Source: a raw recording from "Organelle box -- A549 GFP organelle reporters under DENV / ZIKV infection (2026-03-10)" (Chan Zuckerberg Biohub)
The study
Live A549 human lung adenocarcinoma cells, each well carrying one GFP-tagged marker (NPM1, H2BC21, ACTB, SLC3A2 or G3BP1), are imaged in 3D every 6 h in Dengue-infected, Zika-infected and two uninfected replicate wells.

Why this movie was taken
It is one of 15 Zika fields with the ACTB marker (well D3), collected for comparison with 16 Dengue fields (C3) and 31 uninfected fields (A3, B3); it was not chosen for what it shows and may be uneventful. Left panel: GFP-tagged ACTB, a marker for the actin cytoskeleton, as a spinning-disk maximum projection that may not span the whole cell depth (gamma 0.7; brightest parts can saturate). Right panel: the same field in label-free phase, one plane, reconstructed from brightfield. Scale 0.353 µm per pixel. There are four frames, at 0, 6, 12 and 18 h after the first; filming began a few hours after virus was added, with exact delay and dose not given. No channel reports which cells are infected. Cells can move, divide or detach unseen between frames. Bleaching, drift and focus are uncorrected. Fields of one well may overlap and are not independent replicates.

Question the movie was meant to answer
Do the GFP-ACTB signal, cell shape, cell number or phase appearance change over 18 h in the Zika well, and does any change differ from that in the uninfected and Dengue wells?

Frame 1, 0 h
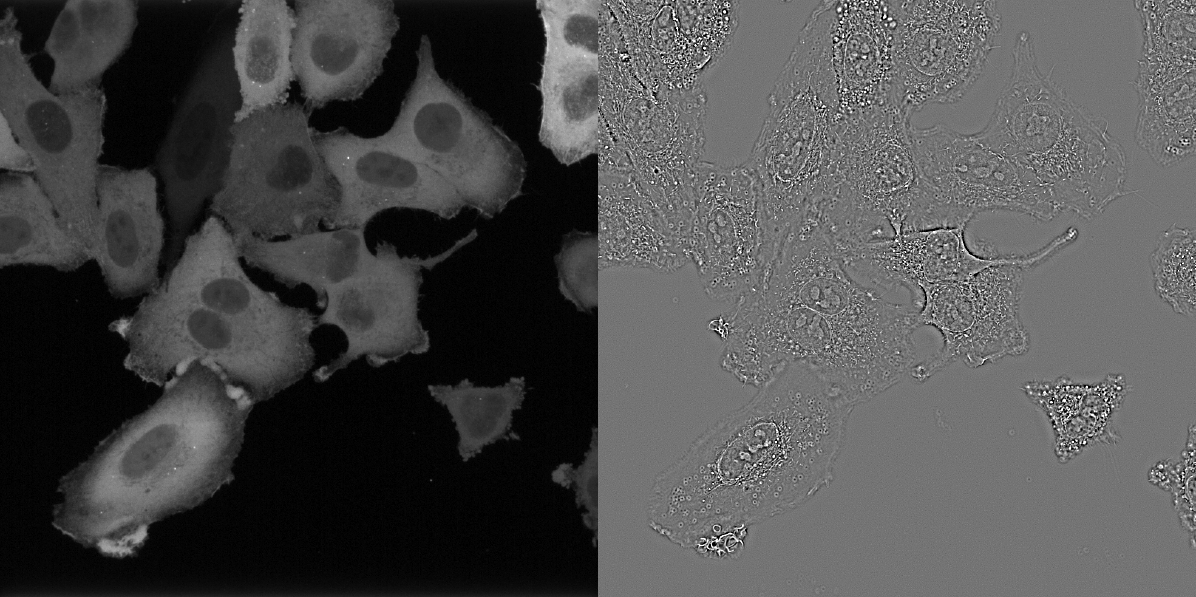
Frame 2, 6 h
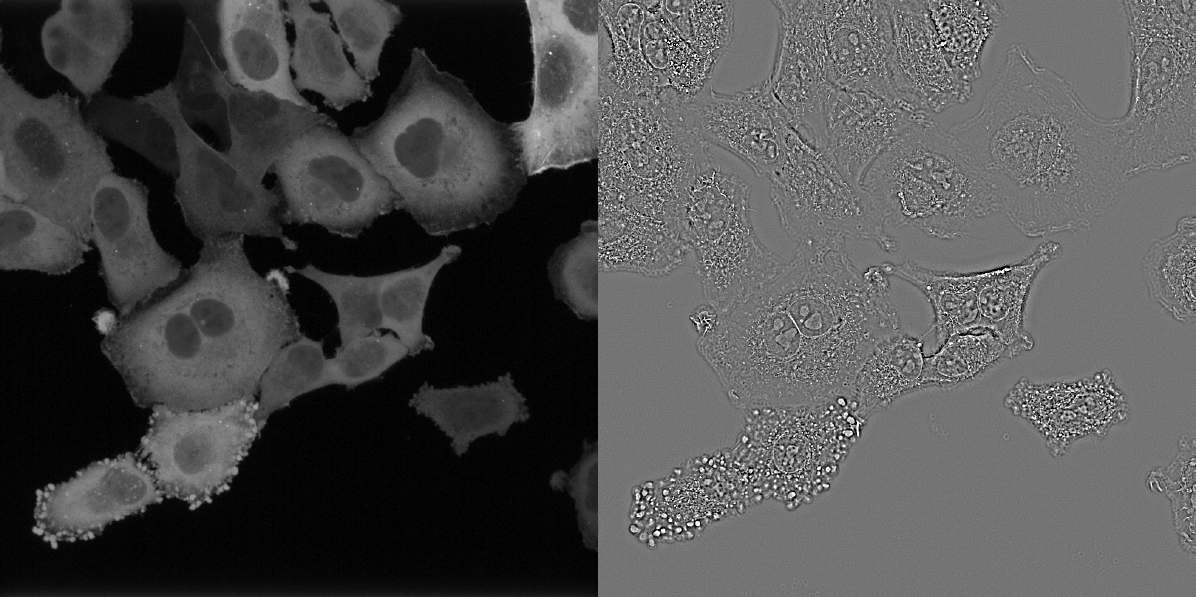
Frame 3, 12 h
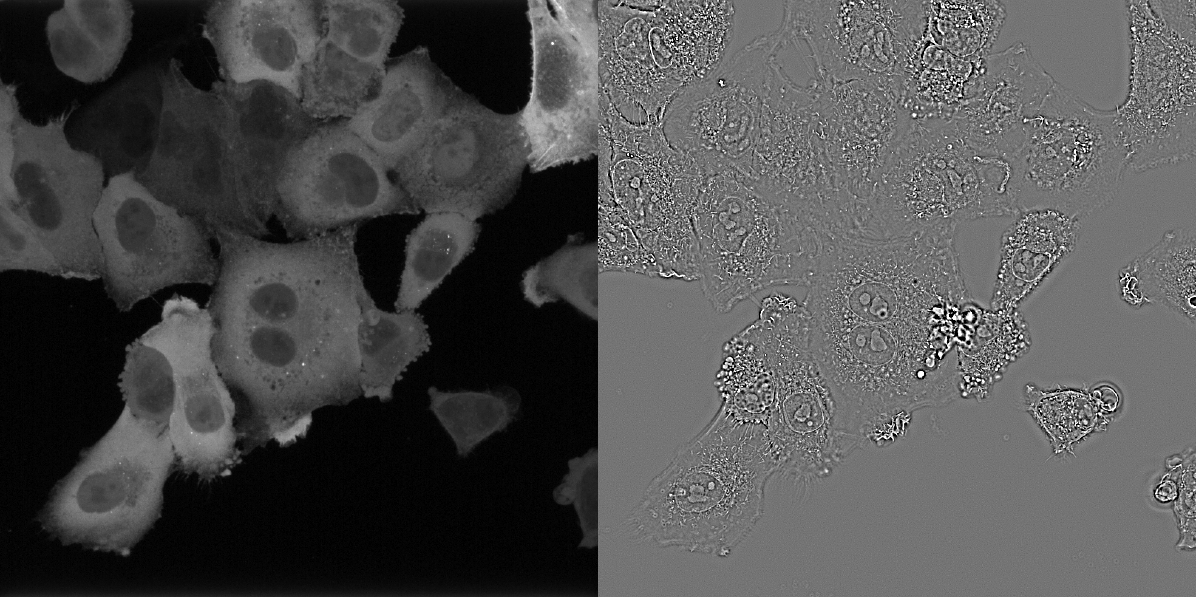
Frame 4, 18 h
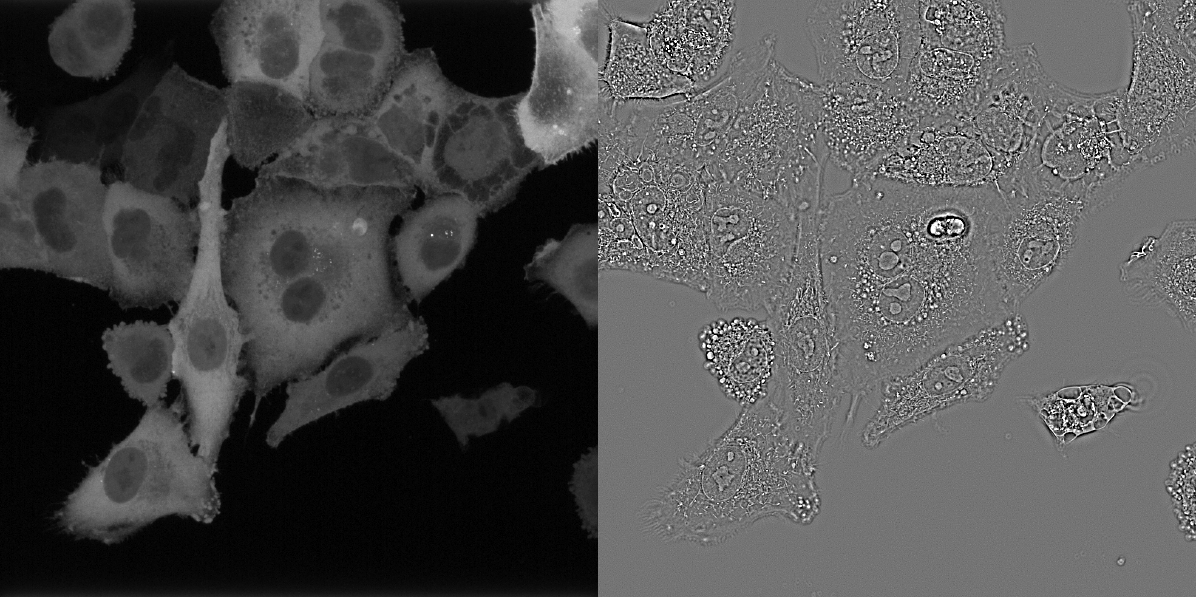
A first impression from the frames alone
Nuclear depletion of GFP-ACTB is lost before large compartments surround the nucleus. Seen: at 12 h this cell's nucleus is brighter than its dim, mottled cytoplasm (about 1.3 times, from the earlier notes), while nearly all other nuclei are darker than their cytoplasm. At 18 h the nucleus is still relatively bright and large GFP-free compartments ring it. Known: actin monomers shuttle through the nucleus by regulated import and export, and cell stress can make nuclear actin accumulate. Inference: altered actin transport or a leaky envelope may precede vacuolation. Thinned cytoplasm in the projection could give the same ratio, and identity with the cell present at 6 h is uncertain. It is one cell.

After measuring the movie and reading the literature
Two Zika-well cells with unusually actin-bright nuclei
In one Zika-well field, two touching cells had nuclei about half as bright again in tagged actin as the nucleus seen in that place six hours earlier, and six hours later both contained actin-free holes, but seven other hole-bearing cells that I followed by eye did not show this.

First, what could not be tested. There are no single z-planes, no leak or lamin marker, no infection marker, and no frame between 6 and 12 h. A maximum projection can mix nucleus with cytoplasm above and below it, so geometry could have produced part or all of the ratio change.

The flagged observation is in the pixels. Most A549 cells exclude GFP-actin from the nucleus, with movie medians of 0.53-0.76 of cytoplasm. In about 180 nuclei at 12 and 18 h, this cell is the only clearly outlined one brighter than its cytoplasm: 1.27 at 12 h and 1.71 at 18 h, stable to moving the regions. Against its brighter, hole-poor cytoplasm it is 1.04 and 1.19: near equality, not strong accumulation.

Two details matter. The nucleus occupying that place measured 121 at 6 h and 184 at 12 h, while two neighbours stayed flat. And the touching upper-left cell has matching nuclear levels (187, then 155, against 184, then 158) and holes at 18 h, though its nucleus reaches only 0.82 of its brighter cytoplasm. One large cell filled their joint outline at 6 h, and summed GFP then differs by about 7%. Sisters are likely but not shown; a 0 h outline gave a much lower sum. Eight probable daughters in uninfected and Dengue fields exclude actin (0.54-0.74), so recent division alone is a poor explanation.

Several results go against the larger claim. The flagged cytoplasm is already mottled at 12 h, so order is unresolved. Both nuclei dim from 12 to 18 h, so the final ratio increase is cytoplasmic. Of seven other hole-bearing cells followed by eye, none had equalised at 12 h; six had lower nuclear signal at 18 h, and their ratios mostly rose anyway. That is what dilution by holes predicts. One Zika cell has nuclear signal of 177-191 with normal exclusion, so the absolute level is not itself abnormal. Two other high readings, one in the Dengue field and one in the main field, remain unresolved.

No paper comes with the record. Zika-induced ER vacuoles and paraptosis-like death are known. The nearest opened paper reports nucleoporin alteration by Dengue and Zika; what remains new is only a live nuclear GFP-actin rise in one pair of cells, not found in a limited open search.

Verdict: one real event in two cells, in one of six movies. A failed nuclear barrier is plausible (about 45% including altered transport), but mechanism, infection and link to vacuolation are untested, and generality is contradicted.

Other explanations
1. Projection geometry or z-window (about 25%): cytoplasm above or below the nucleus adds to it, and rounding, thinning or holes change the ratio. FOR: max projection of unknown depth; not testable here. AGAINST: T is spread, with a sharp bright oval containing a dark spot, brighter than its surroundings; neighbours did not shift.
2. Only the cytoplasm thins or fills with holes (about 15%). FOR: T's cytoplasm falls; the 12-18 h ratio gain occurs while the nucleus falls. AGAINST: at 12 h both nuclei are about 52% above the 6 h occupant. Survives if T and UP are different cells.
3. Ordinary early-G1 state (about 10%). FOR: division is likely; one lobe of an uninfected daughter gives 0.76, and a ZIKV_13 daughter 1.11, though its annulus includes a dim cell (p75 0.76). AGAINST: eight probable daughters (two uninfected pairs, two Dengue pairs; a mitotic cell was seen beforehand for three pairs, inferred for one) give 0.54-0.74. Time since division is unknown.
4. Regulated import or export block instead of a leak: not separable; included in the best explanation.
5. Migrant cell or fusion (about 5%): the 6 h gap leaves it open.
6. Gamma, saturation, bleaching, drift: not sufficient; raw grey keeps the order, saturated pixels are negligible, neighbours flat.

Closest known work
Nearest opened: PMC7354628 (passages). Dengue and Zika infection alters nucleoporins (Zika: TPR, Nup153, Nup98) via NS2B3 in fixed Huh-7 cells and blots. Same: a virus-linked threat to the nuclear barrier. Differs: in the passages returned, actin is only a loading control, and no leak test, live imaging or link to vacuoles appears; not read whole. What is left as new: a live rise of nuclear GFP-actin in a pair of cells that later carry holes.
PMC6971992 (review, passages): Zika causes ER-derived vacuoles and paraptosis-like death, citing Monel 2017 (not opened). Same: the holes. Differs: no nuclear actin in the passages read.
PMC8379325 (passages): Zika rearranges F-actin in fixed Sertoli cells. Differs: no nuclear actin pool in the passages read.
PMC6694222 (abstract; passage search gave no match): importin-9 and exportin-6 shuttle actin. Differs: no virus mentioned.
Abstract only: PMC7697661 (vacuoles in Zika-infected neural progenitors), PMC10766649 (SUN2, cytoskeleton and flaviviruses), PMC3347030 (review of nuclear actin and lamins in viral infection).

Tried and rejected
Correction to the earlier draft: the survey covers 180 nuclei in frames 3-4 plus 25 in main frames 1-2, not about 130. Its centres were hand-set, unblinded, and not all well placed.
Movie-frame median N/C: main 0.55, 0.61, 0.54, 0.57; at 12 and 18 h ZIKV_6 0.63, 0.76; ZIKV_13 0.62, 0.63; Dengue 0.55, 0.61; uninfected 0.57, 0.53 and 0.55, 0.56. ZIKV_6 rises at 18 h; with one field this is only a lead. Uninfected: 0 of 60 above 1, maximum 0.94.
High readings checked: uninfected2 0.94 was misplaced (0.69 on re-measurement); uninfected1 0.90 has a brighter neighbour and image edge; Dengue 0.94 is a very dim cell (32/34; p75 0.80) and stays unresolved; ZIKV_6 0.97 became 0.80; ZIKV_6 0.88 became 0.83; ZIKV_13 1.00 includes a dim cell (p75 0.76); main 1.02 (p75 0.82) stays unresolved, lacking a clear nuclear outline.
Hole-bearing cells followed by eye, nucleus 12 to 18 h and N/C: lower neighbour 112 to 106 (0.55, 0.75); ZIKV_6 dim 95 to 68 (0.70, 0.84); ZIKV_6 second 177 to 150 (0.66, 0.77; an earlier ROI read 191 and 0.76 at 12 h); ZIKV_13 136 to 118 (0.84, 0.70) and 118 to 121 (0.69, 0.87; another ROI 124 and 0.80); Dengue 142 to 124 (0.55, 0.62) and 136 to 115 (0.69, 0.70). The ratio therefore rises in 6 of 7 (one by only 0.01) without the nucleus gaining more than 3 units, which favours hole dilution for ordinary vacuolating cells. The ZIKV_6 second cell has a high absolute nuclear level (177-191) with ordinary exclusion, so 184 alone is not abnormal; matched levels in T and UP are weak evidence of kinship.
Gross envelope collapse: a rim is still visible in phase at 18 h; small leaks cannot be judged.

